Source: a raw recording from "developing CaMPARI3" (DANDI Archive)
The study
CaMPARI is a fluorescent calcium sensor that violet light converts permanently from green to red while calcium is high. Its fluorescence also dims reversibly on binding calcium. To develop CaMPARI3, the authors expressed CaMPARI1 and candidate variants in mice with viral vectors and compared them by two-photon imaging of the living visual cortex.

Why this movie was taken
It is one of many recordings in that comparison. Living mouse AAV CaMPARI 1 C10 (P60), local AAV injection of CaMPARI1; primary visual cortex, 120 µm deep by the recording's name; 950 nm; recorded after photoconversion. Whether stimuli were shown is not stated. Left: fluorescence (darker when calcium rises). Right: same area, fall below each pixel's 85th percentile in this clip, in noise units, 1 (black) to 25 (white), so dimming looks white. Raw rate 30 Hz, 8 frames averaged, about 0.27 s per frame, 0 to 39.73 s; raw frames 1134-2333 of 9640. Central 492x492 px; no scale; may be rotated or mirrored. Smoothed 0.40 s in time, and in space (right more). The excerpt was chosen using the authors' traces, not at random. No motion or bleaching correction stated; noise mottle, tissue movement, bleaching, stray light and vessel shadows can also show on the right.

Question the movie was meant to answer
Does CaMPARI1 fluorescence change over time in this field, and if so where, when, and is it local or field-wide?

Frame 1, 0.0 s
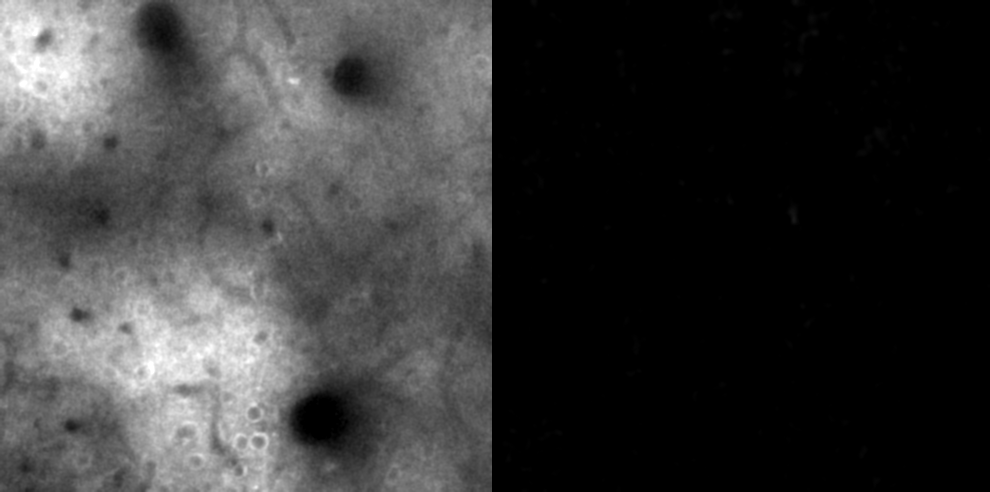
The field is upper visual cortex, probably layer 2/3 at this depth, in a living mouse whose virally infected cells make CaMPARI1. Much of the signal is a continuous haze of neuropil, the intermingled dendrites and axons that carry synaptic traffic, and it is patchy, probably because of uneven expression or vessels overhead. Small bright rings set in it, clearest beside the largest vessel, are probably neuronal cell bodies with sensor in the cytoplasm and less in the nucleus. Blood carries no sensor, so the large dark discs are probably vessels descending through the cortex, and the thin dark branching lines capillaries.

When neurons fire, calcium enters through voltage-gated channels, binds the sensor's calmodulin and reversibly dims its green form; pumps and exchangers then clear the calcium and brightness returns. The recording asks whether such dimming occurs here, in single cells or across the neuropil together. Violet conversion came earlier, so these changes would report ongoing calcium in the remaining unconverted sensor.

At this moment the tissue looks quiet: the dimming map is almost empty, with only faint specks at noise level. Nearly every pixel is thus close to its own bright level, consistent with low calcium, although bleaching later in the clip would also make the start look bright.

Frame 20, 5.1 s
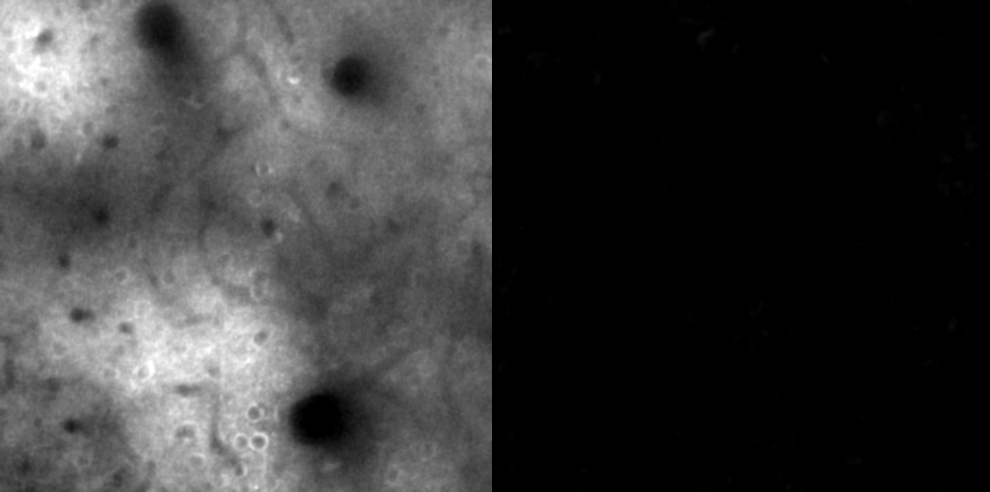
One neuron probably fired a brief burst and recovered, while the surrounding neuropil stayed quiet. A cell-sized patch of CaMPARI1 dimming is absent at 1.6 s and clear at 2.7 s, lying over a ring-shaped, probable cell body in the brightly expressing region above the largest vessel. It has faded to fragments by 3.5 s and is at noise level by 4.3 s. Such a course fits spike-driven calcium entry filling the cytoplasm, then return to baseline within about a second or two, paced by calcium clearance and by calcium leaving the sensor.

A fainter arc, near a capillary farther up the field, appears and fades at the same time. It could be a second cell responding weakly, or the edge of the adjacent capillary shifting slightly. Movement explains the stronger patch less well: it is a pure fall of roughly 10% with no matching brightening on its other side, neighbouring rings stay unmarked, and the tissue as a whole barely moves. By 5.1 s the field is quiet again, so this dimming was local and reversible.

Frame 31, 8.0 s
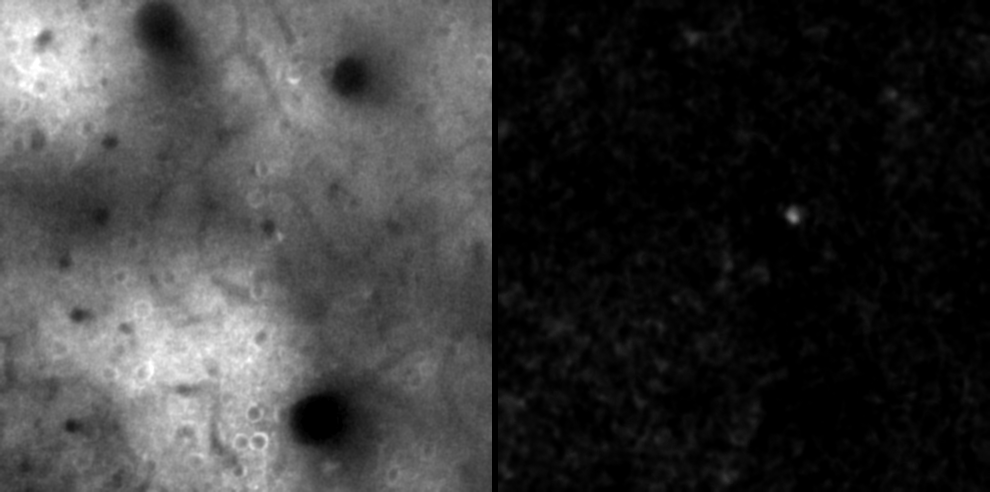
Activity now appears on two scales: one neuron probably fires for longer than the earlier cell did, while the surrounding neuropil begins to dim together. The strongest fall in CaMPARI1 fluorescence is a compact, cell-body-sized spot beside a small dark vessel in mid-field. It first shows at 6.9 s and is still strengthening at 8.0 s, as a small ring there loses contrast. A steady build over about a second suggests continued spiking, with calcium entering faster than it is cleared, and perhaps slow sensor binding.

A much weaker, mottled dimming also emerges by 6.9 s and grows through 8.0 s, most evident in the brightly expressing tissue and weakest around the largest vessel. Shared synaptic input could raise calcium in many dendrites and axons at once. However, a small drop in excitation light or a focus shift could look similar, since brighter tissue shows the same fractional fall more clearly. Whether it recovers will help separate these from bleaching.

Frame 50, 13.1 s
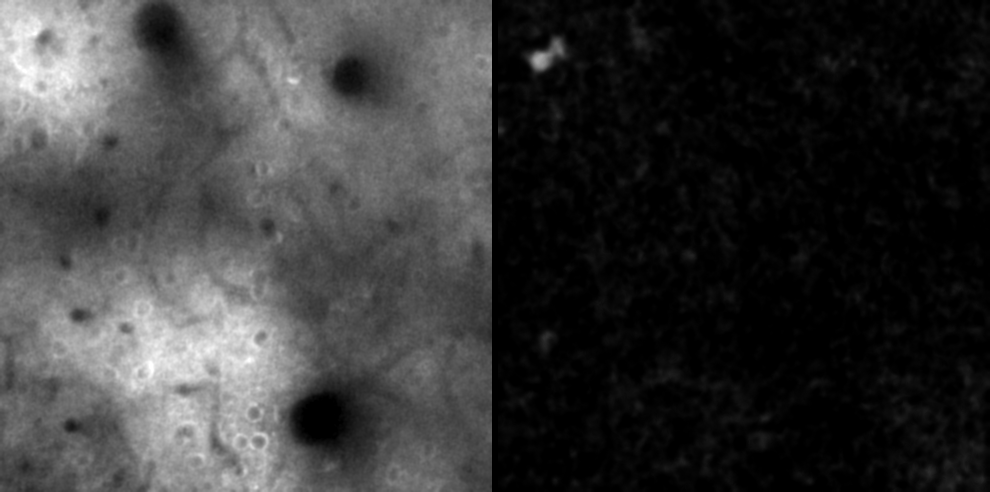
The active neuron and the surrounding neuropil both recovered, the neuropil only partly, and activity then restarted elsewhere. CaMPARI1 in the mid-field neuron stayed dim through 10.7 s, was faint at 11.5 s and back at baseline by 12.3 s. This episode of roughly five seconds is best explained by continued spiking, then calcium clearance. A second, weaker cell-sized spot nearby, toward the brightly expressing tissue, was clear at 8.8 to 9.6 s and gone by 12.3 s, so a neighbouring cell was probably recruited.

The neuropil dimming peaked around 8.8 to 9.6 s, when the whole field was about 3 to 4% below its earlier level, and roughly half of that loss had returned by about 11.5 s. The returning part cannot be bleaching; the part that stays could be bleaching or continuing activity. Fine detail is neither displaced nor visibly blurred, so shared synaptic activity fits better than a focus shift, although an illumination change remains possible.

By 13.1 s a strong two-lobed patch has appeared beside the small dark disc in the upper bright region, absent 0.8 s earlier. It is a pure fall with no brightening along the opposite edge, so one or two cells probably began firing rather than the vessel shifting. Neuropil dimming returns with it.

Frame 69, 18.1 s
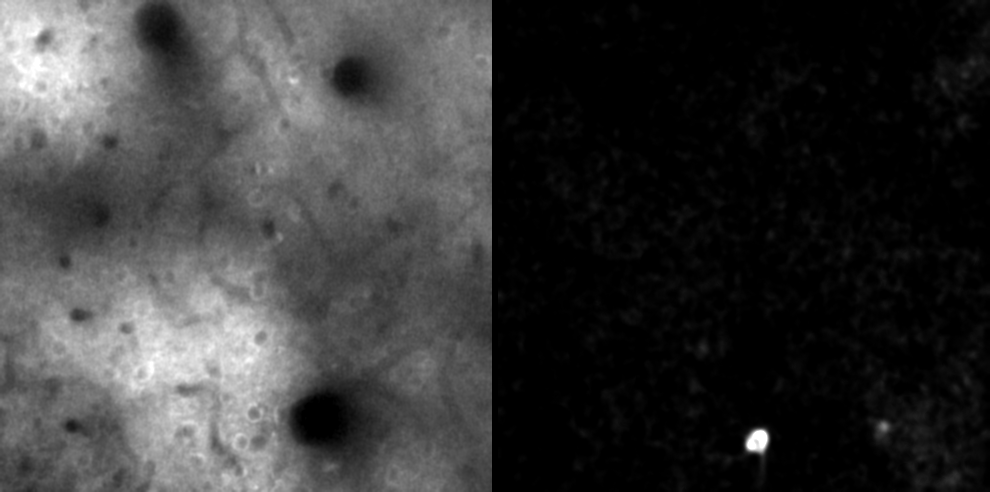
A neuron beside the largest vessel has begun the strongest response so far, probably an intense burst of spikes. Its CaMPARI1 dimming is absent at 16.5 s, a ring at 17.3 s and near the top of the scale by 18.1 s, when its bright cytoplasmic ring has sunk into a dark spot. The initial ring supports a sensor mostly kept out of the nucleus. Adjacent bright rings stay unmarked, so movement or a lighting change is unlikely. A faint thin streak leaves the cell body, possibly a dendrite sharing the calcium rise. A weaker spot across the vessel, probably another cell, starts within about half a second of it.

Earlier, the two-lobed patch persisted to 14.7 s and vanished by 16.5 s, fitting one or two cells firing briefly. Several weaker spots appeared at 13.9 to 15.5 s, then mostly faded, suggesting sparse, staggered activity. The neuropil dimming was not confined to them: it deepened again until about 14 s, to nearly the depth of the first episode, and then eased to a low point at about 17 s. The strong burst began in that trough, so it did not need a field-wide event.

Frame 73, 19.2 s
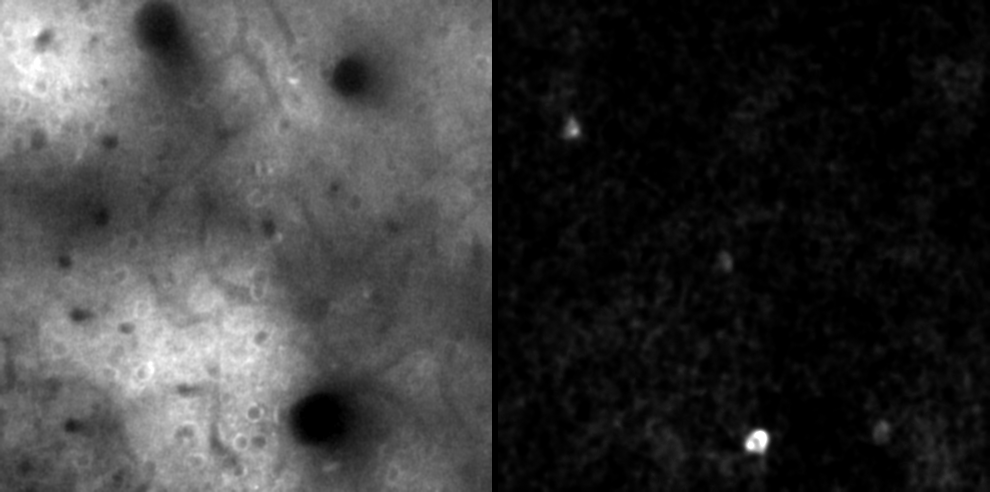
The strongly active neuron beside the largest vessel has passed its calcium peak but is still high, while two other cells have probably begun to respond. The map stays near the top of its scale, but the fluorescence itself shows the turn: CaMPARI1 over the cell is lowest at about 18.4 s, nearly 30% below its resting brightness, and has regained about a sixth of that loss by 19.2 s. A less-dimmed patch inside the cell becomes clearer and the thin streak below it weakens at the same time, both consistent with early recovery. Slowing spiking, calcium clearance and sensor unbinding could each contribute.

A compact spot at the edge of the upper bright region appears at 18.7 s and strengthens to 19.2 s; a fainter mid-field spot follows the same course. Both are much weaker, consistent with fewer spikes, less sensor or cells partly out of focus. The spot across the vessel has become broader and fainter, so that response is weak and not building. Neuropil dimming is returning, having begun again near 18 s, about 12 s after its first onset. Shared input is possible, and the even spacing hints at a timed drive, but an illumination change is not excluded.

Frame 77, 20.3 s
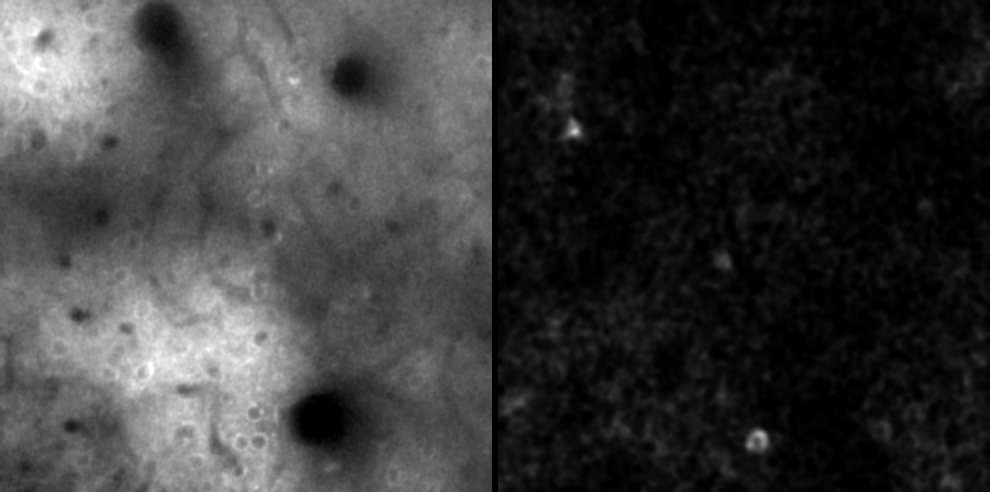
The strongly active neuron beside the largest vessel is recovering, probably because its intense spiking has stopped or slowed and pumps and exchangers are clearing calcium. Its CaMPARI1 dimming falls steadily from near the top of the scale at 19.2 s to a moderate ring at 20.3 s, while its cytoplasmic ring re-emerges from the dark spot. The response is thus reversible, not bleaching. The decline reflects both calcium clearance and unbinding from the sensor, which this movie cannot separate. The weak centre is probably the sensor-poor nucleus, so the less-dimmed patch noted earlier fits cell anatomy as well as recovery.

The other two cells hold their weaker dimming, so their activity is not following this neuron's decline; the spot across the vessel has nearly faded. Neuropil dimming deepens across the field by about another 1% in this second, again clearest in the brightly expressing tissue, so the neuropil is gaining calcium, or losing light, while the strongest cell recovers. A faint elongated patch at the margin of the lower bright tissue strengthens from 19.5 s. That could be an active process or cell, or slight tissue movement.

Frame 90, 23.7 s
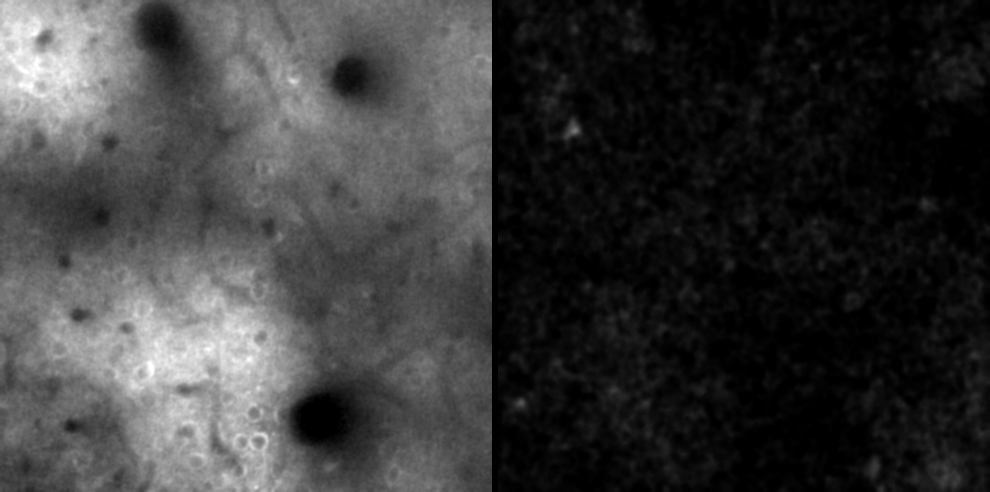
The neuron beside the largest vessel has cleared its calcium load and stopped responding, while a cell at the edge of the upper bright region was active for longer. The first cell's ring of CaMPARI1 dimming is faint by 20.8 s, a trace at 21.3 s and gone by 21.9 s, so even this near-maximal response reversed within about three to four seconds of its peak. The mid-field spot also faded by 21.9 s.

The upper cell peaks near 21.3 s, stays strongly dimmed to about 23 s and is clearly weaker at 23.7 s. That course of about five seconds, with a late peak, suggests repeated spiking rather than slow sensor unbinding alone, since the strongest responder recovered sooner.

The elongated patch at the margin of the lower bright tissue contracts to a small persistent spot, perhaps a weakly active cell or process. Neuropil dimming spans almost the whole field and stays at its deepest level so far, about 5% below the start, from roughly 21 to 23 s before beginning to lift. Shared synaptic activity fits this timing; an illumination change is not excluded, and dimming beyond the largest vessel, which recovers least, may include bleaching.

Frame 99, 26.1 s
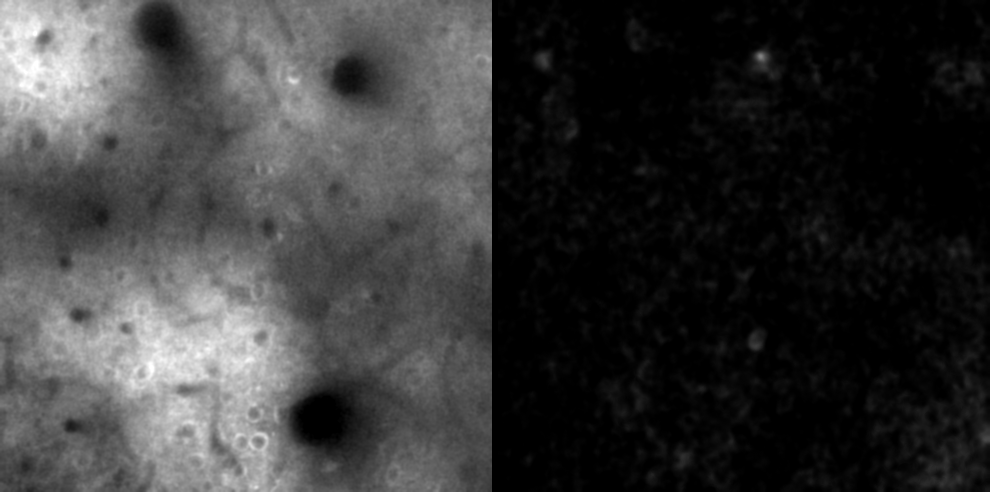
Activity has become sparse again, passing between a few separate cells while most neuropil partly recovers. In the upper bright region, a compact cell-sized spot of CaMPARI1 dimming appears at 24.0 s beside the small dark disc, is clear by 24.5 s, holds to 25.6 s and is fading at 26.1 s. That fits a brief spike train and then calcium clearance. It lies on the stronger lobe of the earlier two-lobed patch and is again a pure fall in brightness, so the same cell has probably fired a second time, now without its neighbour.

The longer-active cell at that region's edge declines to a faint trace. Two weak spots build from about 25.3 s. One is near the upper capillary. The other, at the margin of the lower bright tissue, lies on the ring-shaped cell that dimmed at 2.7 s, so that first responder is probably active again, more slowly this time.

The lower bright neuropil has recovered further, again arguing against bleaching as its main cause. Weak dimming beyond the largest vessel persists, so slow local activity, drift or bleaching remains possible there.

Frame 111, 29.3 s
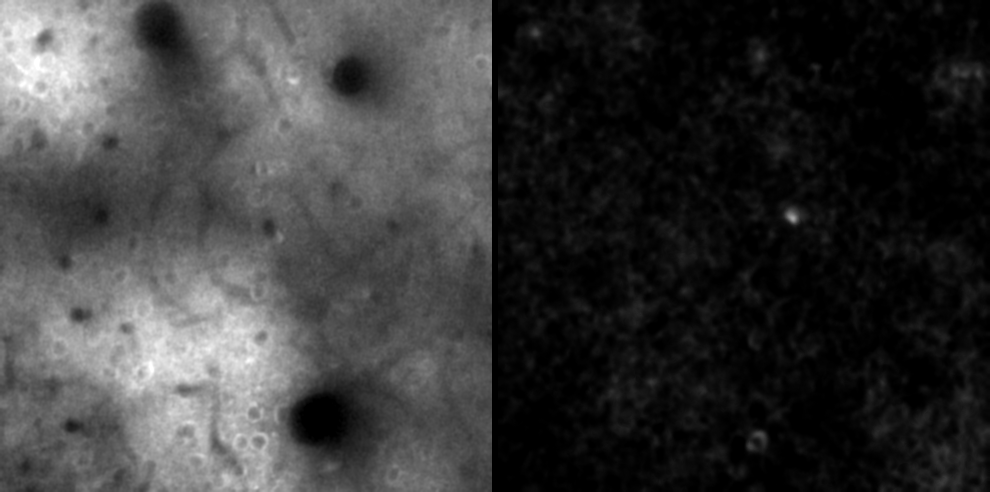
The neuron beside the largest vessel probably fired a second intense burst; the dimming lies on exactly the cell that responded at 18 s. Its CaMPARI1 dimming is a faint ring at 26.7 s, near the top of the scale by 27.2 to 27.7 s, then falls to a weak ring by 29.3 s. The loss of fluorescence is about two-thirds as deep as the first time, suggesting fewer spikes. The rise takes about half a second and the decline longer, as expected if spikes load calcium quickly and clearance and sensor unbinding set the return. The weak centre again fits a sensor-poor nucleus, and the unmarked neighbouring rings argue against movement. The cell across the vessel also dims weakly again around 28 s, as it did with the first burst.

As this cell declines, a compact mid-field spot appears at 28.3 s and stays clear from 28.8 to 29.3 s. It lies on the neuron that was active from 7 to 11 s, so this is a repeat rather than a new cell. The upper capillary spot peaks around 27 s and fades, fitting a transient cell or process response. The first responder at the lower bright margin wanes slowly, and a small spot near it comes and goes around 28 s.

Faint neuropil dimming spreads widely from 28.8 s, after the burst has peaked; shared input or an illumination change could produce it.

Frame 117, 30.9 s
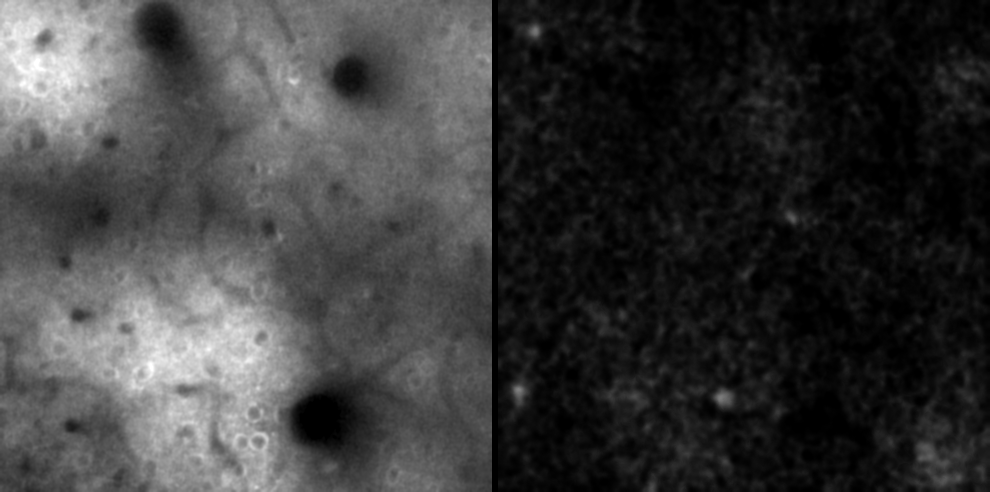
Activity has passed to new cells as the burst neuron recovers and the field begins to dim together again. The neuron beside the largest vessel finishes clearing its calcium: its CaMPARI1 ring is faint by 29.9 s and indistinguishable from background by 30.9 s. The mid-field cell falls to about half its peak dimming by 30.4 s and then stops recovering, so its calcium probably remains raised.

Two compact spots then rise in the lower tissue. One, at the outer margin of the bright region, is just detectable at 30.4 s; the other, beside a capillary near the largest vessel, starts around 30.7 s. Both are clear by 30.9 s, and probably mark two cells beginning to fire almost together. A weaker spot beside the small dark disc in the upper bright region also strengthens slowly, though vessel movement could contribute there.

Neuropil dimming deepens from about 30.4 s, as these cells start, and is strongest beyond the largest vessel. Its earlier onsets near 6.5 and 18 s were also about 12 s apart, so a timed shared input is plausible; an illumination change and, beyond the vessel, some bleaching remain possible.

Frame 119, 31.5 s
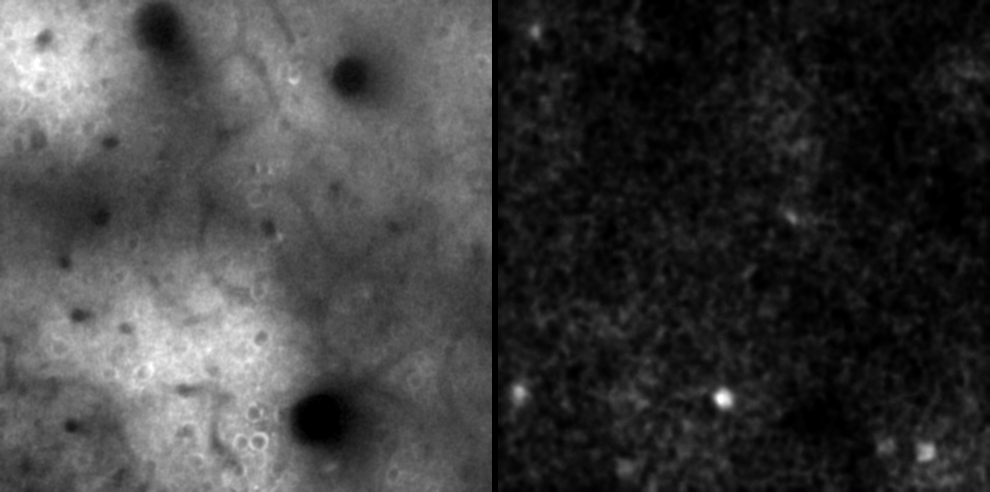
At least three cells are now probably active together in the lower tissue, each with its own time course. The cell beside the capillary near the largest vessel is firing harder: its CaMPARI1 dimming climbs steadily from 30.9 s to near the top of the scale at 31.5 s, so calcium entry is still outpacing clearance. Its dimming is a filled spot rather than a ring, so the focal plane may miss the nucleus, or this could be a thick process; a shift of the adjacent capillary is less likely, given no obvious displacement. The cell at the bright region's outer margin only strengthens slightly, suggesting weaker or slowing spiking.

Beyond the largest vessel, a compact spot, faint at 30.9 s, becomes strong by 31.5 s, with a weaker one beside it. The dimming there is therefore partly local, probably cellular activity, rather than only drift or bleaching. Another weak spot appears in the lower bright tissue.

The neuropil dims with them, by nearly another 1% of field brightness in about half a second, now with almost every part of the field affected. The cells fall about 9 to 15% more than their immediate surroundings, so this field-wide change cannot account for them, but the shared onset fits common input reaching both.

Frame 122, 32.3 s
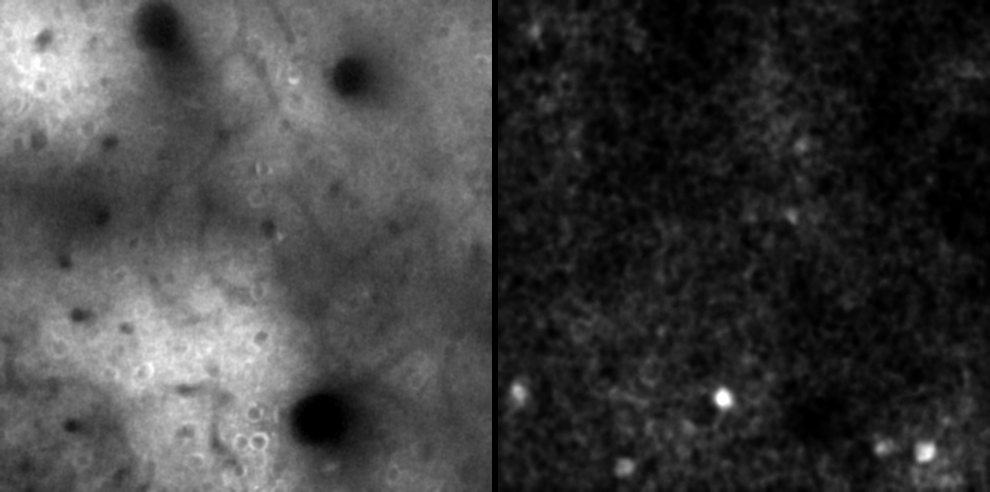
The cells in the lower tissue keep firing together, and several responses are still strengthening, so calcium entry is matching or exceeding clearance. The cell beside the capillary is at the top of the map's scale from about 31.7 to 32.3 s, but its fluorescence shows the course: CaMPARI1 is lowest at about 32.0 s, roughly a fifth below its level before the response, and then levels off. No process can be followed from it above the surrounding mottle, so whether this is a cell body or a thick process stays open.

Beyond the largest vessel, the stronger spot climbs near the top of the scale while its neighbour strengthens only slightly. The cell in the lower bright tissue builds more slowly and remains weaker, and the outer-margin cell holds steady. These differing courses suggest separate spike trains, perhaps with shared drive.

In the upper half of the field, a weak cell-sized spot emerges and the mid-field neuron stays partly dimmed, so activity is not confined to the lower tissue. The spot beside the small dark disc weakens slightly. Neuropil dimming levels off at the deepest point so far, about 6% below the start, while the strong responses remain local.

